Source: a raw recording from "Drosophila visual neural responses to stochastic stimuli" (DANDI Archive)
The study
The authors image neurons of the motion-detection circuit in the optic lobe of living fruit flies during visual stimulation. They alter ion channel expression in single cell types to ask how the timing of excitatory and inhibitory inputs affects speed tuning.

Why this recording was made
It is one of many, not chosen for what it shows, and may be uneventful. This is a control female, no manipulation listed, labelled CT1_GC6f / CT1_GC6f_Lobula; other flies in the set carry RNAi against the calcium channel cacophony in CT1. The inhibitory amacrine cell CT1 expresses GCaMP6f (brighter when calcium rises), imaged by two-photon at 930 nm. One greyscale fluorescence panel; no structures are labelled in the frames. Visual stimuli were used, but what was shown during this clip is not stored. 195 frames, 0 to 59.69 s, each averaging 4 raw frames (about 0.31 s), so faster changes are blurred. Times assume 13 Hz; the series header says 3 Hz, taken as an error. Scale not recorded. Frames appear already motion-corrected (possible black margins and jumps), with 1 px smoothing, fixed contrast and 2x enlargement; no bleaching correction. Horizontal stripes or uniform background flicker are probably stray stimulus light.

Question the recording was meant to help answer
How does calcium in CT1 of a control fly behave over time during visual stimulation?

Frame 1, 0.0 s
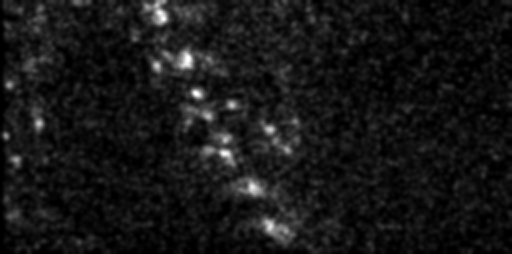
CT1 is a single, very large amacrine cell, one per optic lobe, with a terminal in nearly every visual column of both medulla layer 10 and lobula layer 1. In other work, the thin neurites between its terminals isolate them electrically, so each behaves as a local unit. Medulla terminals respond to brightening and lobula terminals to darkening, the latter driven largely by Tm1 and Tm9, and they release GABA onto T4 and T5, the first direction-selective neurons. Voltage-gated calcium channels such as cacophony should couple depolarisation to calcium entry and release. This control fly gives the normal calcium time course against which cacophony knockdown can be compared.

At the start, CT1 carries GCaMP6f signal in discrete compartments rather than as one continuous arbor: a slanting band of compact bright spots, with a looser cluster beside it. Given the lobula label, the band is probably a row of columnar Lo1 terminals cut by the imaging plane; the faint spots near the opposite edge could be terminals of another layer, but that is a guess. The terminals differ strongly in brightness, which could mean different calcium levels, indicator amounts or depth in the focal plane. One frame cannot separate resting from stimulus-evoked calcium.

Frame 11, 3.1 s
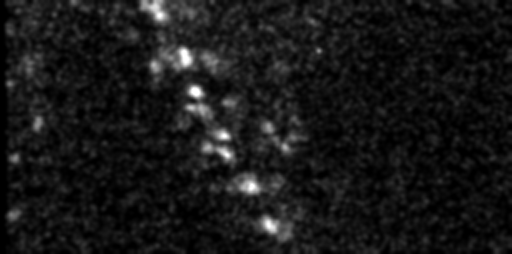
CT1's band terminals brighten together by about a fifth over the first two to three seconds, a modest rise that the looser cluster does not share. The band climbs from 0.6 s to a peak between 2.5 and 3.1 s, and nearly every terminal in it takes part: the isolated compact terminal is brighter by 0.6 s, the upper member of the pair below it gains gradually up to about 2.5 s, and the lowest terminal peaks at 3.1 s. Even the small terminal beside the band, which otherwise flickers, is brighter at 2.5 to 2.8 s.

A darkening over these columns could do this, by raising Tm9 and Tm1 drive and so calcium entry in each terminal separately. The rise is larger than independent flicker of the terminals would usually add up to. However, the terminals also shift by a fraction of their width between frames, so slight movement that brings the whole band nearer to focus could produce the same gain. Underneath it, the persistent signal probably reflects resting calcium plus indicator content, since CT1 may hold some calcium channels open at rest; that is a guess.

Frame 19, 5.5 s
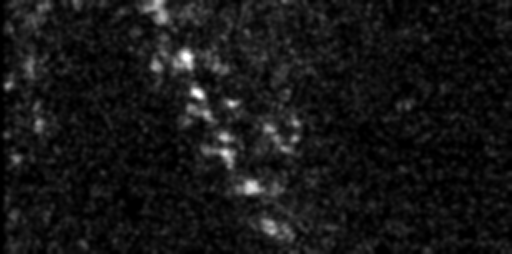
CT1's band settles back from its early peak, losing about a tenth or a little more, with the change uneven between terminals. Most band terminals drop between 3.1 and 3.4 s. The upper member of the mid-band pair, which had been brightening earlier, falls furthest, dims further by 4.0 s and stays lower, while the lowest terminal fades after 4.3 s. The isolated terminal above the pair weakens only slightly and is still among the brightest, so bleaching or a large fall in the whole cell's calcium is unlikely.

If these are real calcium decreases, Tm9 and Tm1 drive to those columns has probably weakened, letting channels close while pumps clear calcium, and those terminals would release less GABA onto T5. Unequal falls fit electrically isolated terminals. However, the pair member and the lowest terminal also change outline as they dim, so a slight shift in focal plane remains as good an explanation. The looser cluster and the small terminal beside the band rise and fall between neighbouring frames without a lasting trend, and no rhythm suggests a stimulus.

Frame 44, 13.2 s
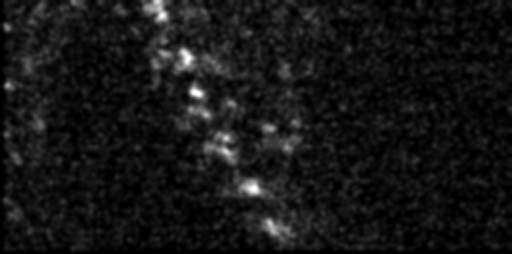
CT1 holds a fairly steady, compartmentalised calcium signal over these eight seconds, with no arbor-wide transient. The clearest change is local: the lower member of the mid-band pair is weak at about 8.3 to 9.2 s and then about a third brighter at 11.4 to 12.9 s, before weakening again by 13.2 s, while the terminals around it do not follow. The isolated bright terminal and the large one below the pair remain among the strongest, so there is little sign of substantial bleaching or of calcium running down.

The dimming I described earlier now looks partly temporary: the upper member of the pair is bright again at 9.2 s before weakening, and the lowest terminal regains a compact bright core by 8.0 s. The small terminal beside the band flickers without a trend.

A slow swing in one terminal is what separate Tm9 and Tm1 input to an isolated compartment could produce, but its outline changes as it varies, so a small focal shift is not excluded. Elsewhere calcium entry and extrusion are probably roughly balanced, which could support some tonic GABA release onto T5. Brief or weak local responses could still go unnoticed, so this does not show that the stimulus was absent.

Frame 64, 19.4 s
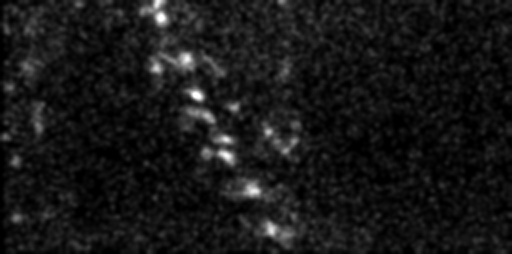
CT1 still shows no arbor-wide calcium transient. The one change that outlasts the flicker is local: the lower member of the mid-band pair is diffuse at 13.2 s, then becomes a brighter, more compact spot from about 16 s and stays that way to 19.4 s. Its upper partner varies without a clear trend, the isolated terminal above stays bright, and the large terminal below briefly weakens at 18.5 s before recovering.

A slow rise confined to one terminal could reflect slightly more depolarisation and calcium entry in that column. However, the spot sharpens as it brightens, so a small focal shift is at least as likely. Faint threads beside the upper band terminals are also clearest at 19.4 s; they may be thin CT1 neurites, the kind thought to isolate its terminals electrically, but noise could produce similar lines.

The persistence of the bright terminals still fits a maintained resting calcium level, with no sign of substantial bleaching.

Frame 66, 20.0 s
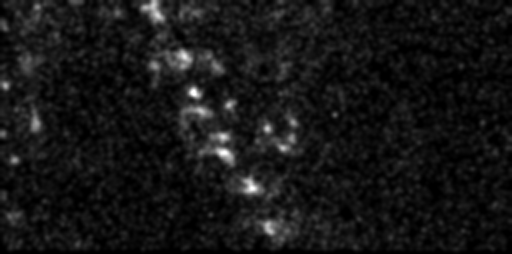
CT1 shows no calcium event in this 0.6 s: the same terminals stay lit, and none brightens or dims for longer than the frame-to-frame flicker. The lower member of the mid-band pair weakens and spreads at 19.7 s, then is bright again at 20.0 s. A dip and recovery that fast is hard to explain by calcium, since GCaMP6f usually takes some hundreds of milliseconds to decay, so photon noise or a small focal shift is more likely. The isolated terminal above it stays bright, which still fits a maintained resting level.

The threads beside the upper band terminals blur by 19.7 s, and the one on the side of the looser cluster breaks into two patches by 20.0 s. Signal persists at that place, so CT1 probably does have processes there, but their thin, continuous outline at 19.4 s is weak evidence for isolating neurites.

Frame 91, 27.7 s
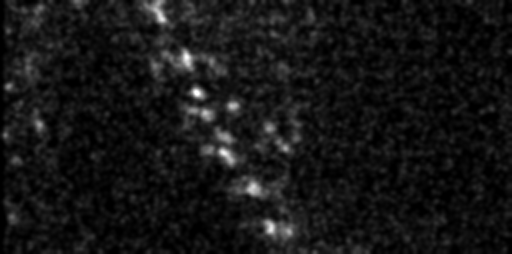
CT1 still holds its calcium signal terminal by terminal, and the clearest slow change over these eight seconds is in the isolated terminal. It sinks to about a quarter below its usual level at 22.5 to 22.8 s, recovers within a frame or two, then climbs to about a sixth above usual from 24.6 to 25.8 s before settling. Part of the band shares the dip: the upper band terminal, the process below the isolated one and the two lowest terminals are dimmer at 22.5 to 22.8 s. The lower member of the mid-band pair weakens for only one frame, after being strong until then.

A drop in Tm9 and Tm1 drive to several neighbouring columns could do this, since lobula terminals lose calcium when their part of the scene brightens (PMC8371135). However, the compact upper spot of the looser cluster does not dim with them, the dip is little larger than coinciding flicker would give, and a momentary focal shift would look the same.

The small terminal beside the band follows a different time course: it is weak from about 23.4 to 25.5 s, lowest at 23.7 and 25.2 s, while the isolated terminal climbs, and it recovers by 25.8 s. Local input could explain this, but it has flickered throughout. The brain also moves during this stretch, as the correction margin at about 24 s and again at 27.7 s shows, so I would not call any of these a response.

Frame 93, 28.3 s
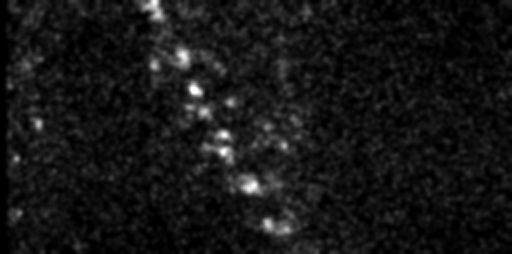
CT1 shows no clear calcium event in this 0.6 s, but its terminals drift in opposite directions. Along the band, the isolated terminal is brighter at 28.0 s and stays so at 28.3 s, the upper member of the mid-band pair gathers into a brighter, compact spot, and the large terminal below gains slightly. Meanwhile the small terminal beside the band dims at 28.0 s and only partly recovers, and the upper spot of the looser cluster fades.

If these were calcium changes, Tm1 and Tm9 drive would be rising in some columns while easing at other processes, which electrically isolated terminals would allow. However, the brain is still moving: the correction margin widens and all the terminals shift together as several change outline. A small tilt or shift in focal plane could therefore brighten the band and dim the processes beside it, and two new frames cannot separate that from local input.

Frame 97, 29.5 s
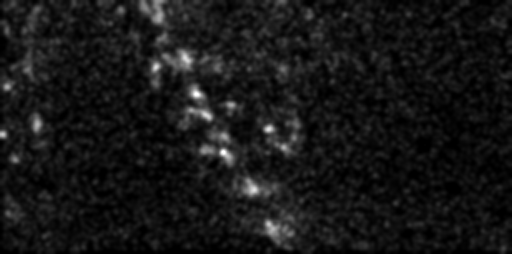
CT1 shows no sustained calcium response here, and the opposing drifts I described at 28.3 s do not continue. The upper member of the mid-band pair keeps its bright core at 28.6 s, loses it by 28.9 s and is still diffuse at 29.5 s. The upper spot of the looser cluster brightens at 28.6 s, nearly vanishes at 29.2 s and is bright again at 29.5 s. The lower member of the pair also dips at 29.2 s and recovers one frame later. GCaMP6f can rise that fast, but repeated reversals without a trend are more likely noise or small focal shifts, especially as the brain has just moved back and the correction margin is gone.

The looser cluster is more informative structurally: a faint strand joins its two spots at 28.6 s, and an arc links them at 29.5 s. They are probably swellings on one curved CT1 process rather than separate columnar terminals, although noise could also link them.

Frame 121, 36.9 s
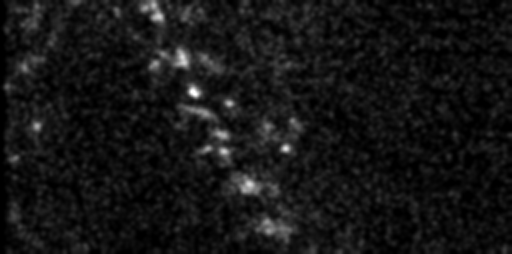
CT1's band now loses signal together, twice, while the looser cluster largely holds. From 31.1 to 32.9 s the band terminals average about a sixth below their usual level, and nearly all of them take part; they are back, slightly above usual, at 33.8 to 34.8 s, and then drop by about the same amount from 36.0 to 36.9 s. The pair's upper member, which had regained signal by 30.8 s, falls most, and the isolated terminal least. The two lowest terminals are bright and compact at 34.2 to 34.5 s and weak by 36.3 s.

Terminals that share no current through their thin neurites could fall together if their columns see the same change: a brightening over this part of the scene lowers Tm9 and Tm1 drive and, in other work, lobula CT1 calcium at that place (PMC8371135). T5 would then receive less GABA. These dips last one to two seconds, exceed what coinciding flicker would give, and leave the terminals' outlines much as they were, so noise or blur is a poor explanation. Movement of the whole band partly out of the focal plane remains possible, and the correction margin is back at 36.9 s.

In the looser cluster, a strand joins the spots at 30.8 s and a beaded curve appears at 33.2 s, strengthening the case for one curved process, though only separate spots remain at 36.9 s. The process below the isolated terminal is a thin, continuous line at 36.9 s, probably a neurite in focus.

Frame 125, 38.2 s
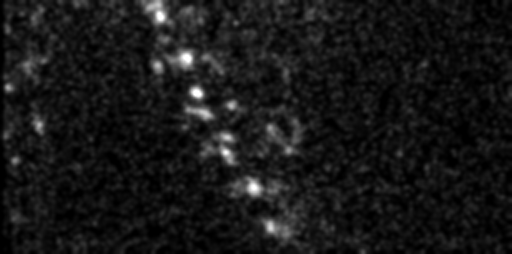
CT1's band terminals recover together, gaining about 30% between 36.9 and 37.5 s and ending slightly above their usual level. Every band terminal is brighter at 37.5 s. The upper member of the mid-band pair and the large terminal below weaken again at 37.8 s, while the isolated terminal and the upper part of the band stay bright. By 38.2 s the large terminal has recovered and the lowest has a compact core, so the preceding dip has ended.

A return of Tm9 and Tm1 drive to these columns, for example as this part of the scene darkens, could refill the terminals with calcium this fast and renew GABA release onto T5. The looser cluster does not follow as one: its upper spot brightens at 37.5 s while its lower spot fades from 36.9 to 37.5 s. Outlines change in some terminals, so the band coming back into focus remains possible.

The process below the isolated terminal swells at one end at 37.5 to 37.8 s, then looks like a short bar, so it is probably a neurite bearing a varicosity rather than a plain thread. Faint arms again link the looser cluster's spots at 38.2 s, supporting one curved or branched process.

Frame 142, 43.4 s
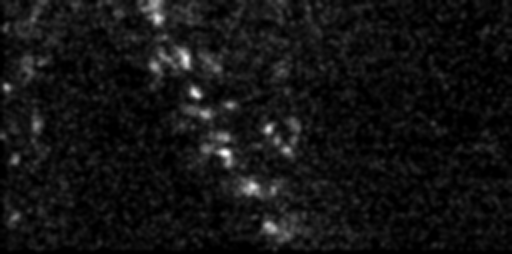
CT1's band keeps the level it regained for about five seconds and then drops sharply. From 38.2 to 43.1 s the band terminals stay at or a little above their usual level, the upper ones and the process below the isolated terminal most clearly. At 43.4 s almost all of them, including the isolated and large terminals, are suddenly weaker, by about a fifth on average. In the mid-band pair, the lower member gathers a bright core from about 41.5 s and still holds it at 43.4 s, while its upper partner swings widely between frames.

The maintained level would fit steady Tm9 and Tm1 drive holding some calcium channels open; the drop could mean that drive has weakened over several columns, but one frame cannot show whether it is more than a flicker or a focal shift, and a correction margin is present from about 42 s.

The looser cluster does not join the drop. Its upper spot is faint at 40.0 s, brighter by 40.6 s and, with some flicker, still bright at 43.4 s, while the lower spot shows no trend. At 43.4 s the cluster resolves into several beads along a curve, which strengthens the case for one curved, varicose CT1 process. The process below the isolated terminal also looks beaded at times.

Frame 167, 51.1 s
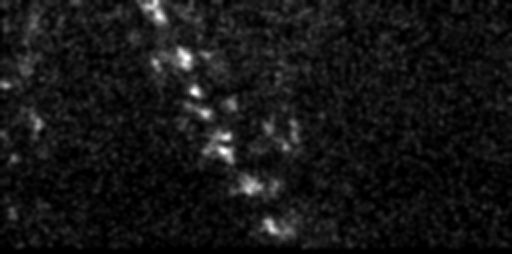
CT1 gives its deepest shared dip so far: the whole band weakens from 43.4 s, is about a quarter below its usual level at 44.3 to 44.6 s, and returns by about 46.5 s. All of the band terminals take part, including the isolated one, which loses about a fifth although it is still among the brightest. Recovery is uneven: the pair's lower member is bright again by 46.5 s, its upper partner by 46.8 s, and the isolated terminal recovers around 47 s but is weak again from 48.9 to 50.5 s while its neighbours hold.

Brightening across these columns could reduce Tm9 and Tm1 drive, lower calcium in each terminal (PMC8371135 reports such decreases) and so ease GABA release onto T5. The fall and return over two to three seconds are slow enough for GCaMP6f to follow, the fall exceeds coinciding flicker, and the terminals keep their shape as they dim, so a real, shared fall in calcium is plausible. The looser cluster's lower spot stays clear at the dip, though its upper spot weakens, so this was not arbor-wide. Movement of the whole band slightly out of the focal plane is the main alternative, and the brain does shift at 45.8 s.

The cluster's upper spot stays weaker after 44.6 s. A side arm appears to join the pair at 51.1 s, so they may be lobes of one terminal.

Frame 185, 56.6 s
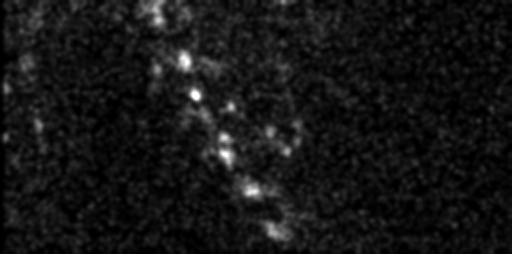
CT1 shows a local gain in the mid-band pair's lower member, without any arbor-wide transient. This terminal brightens by about a fifth from 53.8 s, is strongest at 54.2 s and holds until 55.4 s, dips at about 56 s and is bright again at 56.6 s. The isolated terminal also recovers from a weak spell at 53.2 to 53.5 s, peaks at 54.8 s and then stays bright. The pair's upper member flares for a single frame at 54.8 s, which is more likely noise or a brief focal shift than a calcium transient, since GCaMP6f usually decays more slowly than that.

A darkening over the lower member's column could raise Tm9 and Tm1 drive, calcium and GABA release onto T5 there, and separate time courses fit isolated terminals. Against this, the process below the isolated terminal dims as its neighbours brighten, the large terminal is weak at 52.9 to 53.2 s and recovers by 53.8 s, and the correction margin is back by 54.8 s, so a focal shift remains as likely.

The side arm stays with the lower pair member until 55.7 s, while a dark gap separates the two at 52.9 to 54.8 s, which weakens my suggestion that they are lobes of one terminal. The looser cluster again shows beads along a curve, supporting a varicose process.

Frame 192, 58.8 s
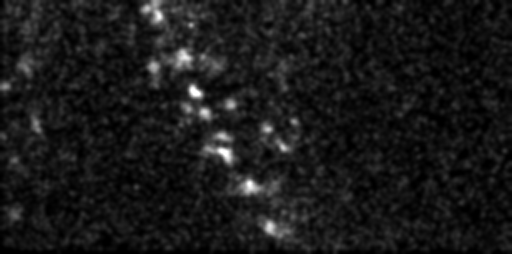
CT1 ends this stretch much as it began, with calcium signal held in separate compartments and no arbor-wide transient. The lower member of the mid-band pair and the large terminal below are both bright at 57.8 s, weaken together at 58.2 s and recover by 58.8 s, while the isolated terminal stays bright. Shared Tm1 and Tm9 input to neighbouring columns could do this, but a one-frame dip is quick for GCaMP6f decay and both outlines change, so noise or a focal shift is more likely.

The process below the isolated terminal regains signal from 56.9 s, so its earlier dimming was temporary. It appears as a bar at 57.8 s and as two spots at 58.8 s, which fits a neurite with varicosities passing through focus. The side arm stays with the lower pair member across a dark gap from the upper one, again favouring two separate compartments.

The isolated terminal's brightness this late still argues against substantial bleaching and probably reflects maintained resting calcium plus indicator content.

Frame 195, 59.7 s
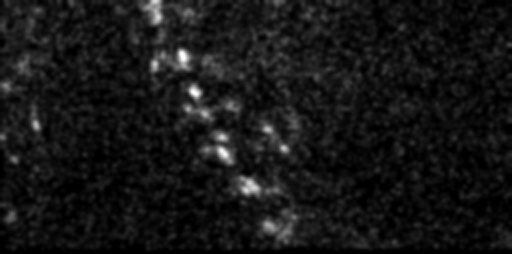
CT1 ends the recording with its calcium still held in separate compartments and no arbor-wide transient. The clearest change is in the band terminal just above the isolated one, which is diffuse at 58.8 s and gathers a compact bright core by 59.4 to 59.7 s. Its total signal barely changes as it does so, so the same light is redistributed, which fits a shift in focus better than stronger Tm9 and Tm1 drive to that column. The small terminal beside the band weakens over the same frames, and the lowest terminal spreads and weakens at 59.7 s.

A bridge now joins the two spots below the isolated terminal, supporting a neurite with varicosities. A faint strand also links the looser cluster's two main spots again.

Over the minute, this control CT1 shows persistent, uneven terminal signals, probably reflecting resting calcium plus indicator content, with little loss in the isolated terminal. On top of this the band's terminals rose and fell together by about 15 to 25% at times, most clearly in the dips near 32, 36 and 45 s. Without stimulus timing these cannot be tied to vision, and small changes in single terminals cannot be separated from noise and movement.

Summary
CT1 is a GABAergic amacrine cell with one terminal per visual column. In other work, thin neurites isolate these terminals electrically. Lobula terminals receive Tm9 and, less, Tm1 input (PMC6338461), gain calcium on darkening and lose it on brightening at their own place in the scene (PMC8371135), and inhibit T5; voltage-gated calcium channels should couple their depolarisation to release.

Here CT1 kept its GCaMP6f signal in separate compartments from 0 to 59.7 s: a band of probable Lo1 terminals and a looser cluster beside it. No large arbor-wide transient appeared, but the band's terminals changed together several times. They rose by about a fifth up to 2.5 to 3.1 s, dipped by about a sixth at 31 to 33 s and again at 36 to 37 s, regained about 30% by 37.5 s and held that until 43.1 s, then fell to about a quarter below usual at 44.3 to 44.6 s and recovered by 46.5 s. The cluster as a whole followed only weakly. Single terminals also varied, for example the lower member of the mid-band pair, which strengthened from about 16 to 19.4 s. The band's mean signal in the last ten seconds was only about 5% below that in the first ten, which argues against substantial bleaching and suggests a maintained resting signal.

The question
The movie answers this partly. It shows that the control CT1 signal persists in discrete, unequal terminals for a minute, with modest shared fluctuations and no clear rhythm; the frames at 0.0, 19.4, 29.5, 43.4 and 59.7 s show much the same arrangement. The shared dips near 32, 36 and 45 s are larger than coinciding flicker would give, last one to three seconds and leave the terminals' outlines largely unchanged, so they are the best candidates for real falls in calcium. Movement of the whole band partly out of focus could still cause them, and without stimulus timing they cannot be called visual responses. In another control fly of this set, 13 of 16 bright terminals rise together by about 40% within a second, near 20 s and again near 49 s; a shared rise of that size and speed would have been seen here, and only the quick recovery at 37.5 s comes close. Averaging to about 0.31 s could hide brief responses, and without a comparison with knockdown flies the movie says nothing about what cacophony contributes.

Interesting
1. Neighbouring terminals keep unequal brightness for a minute. Resting calcium, and perhaps tonic GABA release, could differ between columns, but indicator content and depth could do the same. I am confident of the pattern, not of its cause. Co-expressing a calcium-insensitive red protein and blocking calcium channels would separate these.

2. The looser cluster resolves into beads along a curve, clear at 33.2 and 43.4 s, with partial arcs at 19.4 and 29.5 s, and averaging the whole minute shows five beads on one curve. It is probably one varicose CT1 process, with moderate confidence. A high-resolution stack, or comparison with CT1 in the connectome, would test this.

3. The band's terminals dim together near 32, 36 and 45 s while the cluster largely holds. Because the terminals are thought to be electrically isolated, a shared fall would point to common visual input rather than spread through the cell. I am confident of the shared dimming, but only moderately inclined to a calcium origin. Fast volumetric imaging with a red reference, during known full-field and single-column flashes, would distinguish calcium from focus.

